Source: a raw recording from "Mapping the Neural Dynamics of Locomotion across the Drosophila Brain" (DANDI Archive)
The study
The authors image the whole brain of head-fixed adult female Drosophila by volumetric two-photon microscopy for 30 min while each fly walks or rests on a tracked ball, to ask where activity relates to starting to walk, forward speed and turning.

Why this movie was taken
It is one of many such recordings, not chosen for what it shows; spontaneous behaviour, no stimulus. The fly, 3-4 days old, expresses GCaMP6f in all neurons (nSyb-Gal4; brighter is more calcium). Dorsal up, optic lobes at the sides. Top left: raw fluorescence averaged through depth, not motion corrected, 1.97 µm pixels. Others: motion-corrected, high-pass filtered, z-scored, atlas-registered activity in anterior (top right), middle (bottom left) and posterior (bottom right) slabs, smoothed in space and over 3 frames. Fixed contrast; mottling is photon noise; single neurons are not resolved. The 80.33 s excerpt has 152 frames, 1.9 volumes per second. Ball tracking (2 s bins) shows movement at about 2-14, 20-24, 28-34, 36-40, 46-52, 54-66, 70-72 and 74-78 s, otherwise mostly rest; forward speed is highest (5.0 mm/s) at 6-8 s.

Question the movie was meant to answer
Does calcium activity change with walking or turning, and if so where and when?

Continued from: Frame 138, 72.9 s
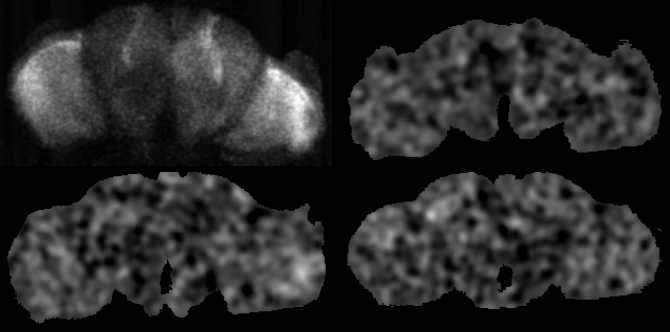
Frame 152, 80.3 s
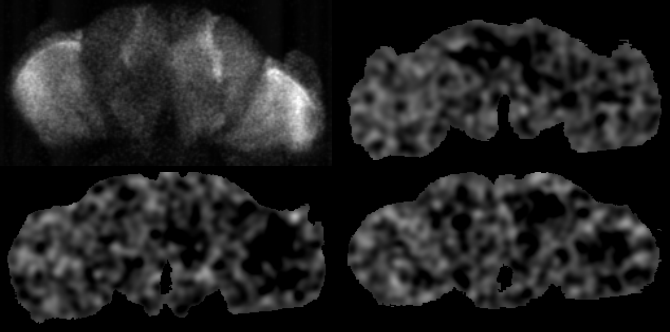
The fly's brain repeats its walking sequence once more, then returns to rest. By 73.9 s the recently active optic lobe is below average in its middle and posterior slabs, while an anterior focus beside the oesophagus appears on that side as the bout begins near 74 s, when the fly turns (43°/s) with little forward walking. This focus strengthens by 75.5 s with ventral middle-slab activity, while the lobe stays low, and both peak at 76.1 s. By 76.6 s activity is broader, favouring that side, with a strong ventral focus, probably premotor neuropil. The lobe refills at 76.6-77.1 s while its partner hardly changes. The dorsal midline hotspot lies at the brain edge and could be displacement, since the raw brain shifts by 1-2 µm at 75.0-75.5 s.

Central activity falls by 77.7 s, before the middle-slab lobe signal, which is gone by 78.2 s. At 80.3 s that lobe and anterior dorsal neuropil are back at the level seen before the first bout, as expected at rest.

Across bouts, calcium rises with walking and turning in broad but transient waves. Oesophagus-side neuropil on one side may add a turn-related signal, but testing that needs turn direction; the repeated difference between the optic lobes is probably a fixed feature of this fly.

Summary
In the walking fly, arousal signals, motor commands, leg feedback and visual input can all change neuronal firing across the brain, and pan-neuronal GCaMP6f reports the pooled calcium. This brain started low and uncoordinated during rest (0.0 s), then alternated between that state and broad waves lasting one to a few seconds. Every bout held at least one: near 3.7, 6.9 and 12.2 s in the first, then 23.9, 28.7, 32.5, 37.8, 50.0, 55.9, 59.1, 64.4, 71.3 and 76.6 s. They usually included dorsal neuropil on both sides and often a stronger focus beside the oesophagus on one side, probably premotor. The optic lobe on that side followed the central brain by about half a second and stayed high from 55.3 s to past 61.7 s. Its partner rose weakly in the same direction and did not oppose it. Rest returned the brain to much the same low level each time (16.5, 44.2, 80.3 s).

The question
Yes for movement, only partly for turning. Calcium rises with walking: broad central waves fell within or next to tracked movement, and rest was mostly quiet. In 2 s bins, central activity correlates equally with forward speed and with turning speed in either direction (r about 0.79 each). The two speeds are themselves correlated (0.78), and each keeps a moderate link when the other is held constant. The rises involved dorsal, posterior dorsolateral and oesophagus-side neuropil, plus one optic lobe. They were transient: troughs near 9.6 and 62 s fell in slower stretches of continuing bouts. Whether activity leads or follows movement is unresolved, because behaviour is in 2 s bins and activity is smoothed. One-sided oesophagus-side activity at 3.7, 50.5 and 55.3 s came with fast turning (123-164°/s), but left-right coding is untested without turn direction.

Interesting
1. One optic lobe barely takes part. During high central activity its raw fluorescence is only about 1% above that during low activity, against about 9% for its partner, whereas in five other flies of this dataset the two lobes change by similar amounts. A fixed difference, such as injury, covered vision or poorer optical access, is likelier than turning; confidence is moderate to high. Test each eye with visual motion and inspect the preparation.

2. Small areas beside the oesophagus on the active lobe's side drop below their average resting level after waves (14.4-14.9, 36.2, 61.7-62.2, 66.0-67.6 s), whether or not the fly stops. This could be inhibition or lost steering drive, but filter undershoot could mimic it, so confidence is low to moderate. Image without high-pass filtering, with a calcium-insensitive red marker, then record identified descending neurons.

3. During quiet, a compact posterior spot in the weaker optic lobe lights up three times at the same place (1.6-2.1, 18.1-18.6, 68.6-69.2 s), each about 2 s or less before movement is tracked or just as it starts. Spontaneous firing of a small group of visual neurons might explain it; confidence is moderate that the spot is real and low for its link to walking. Check whether it recurs across the 30 min, aligned to frame-rate ball tracking and leg video.

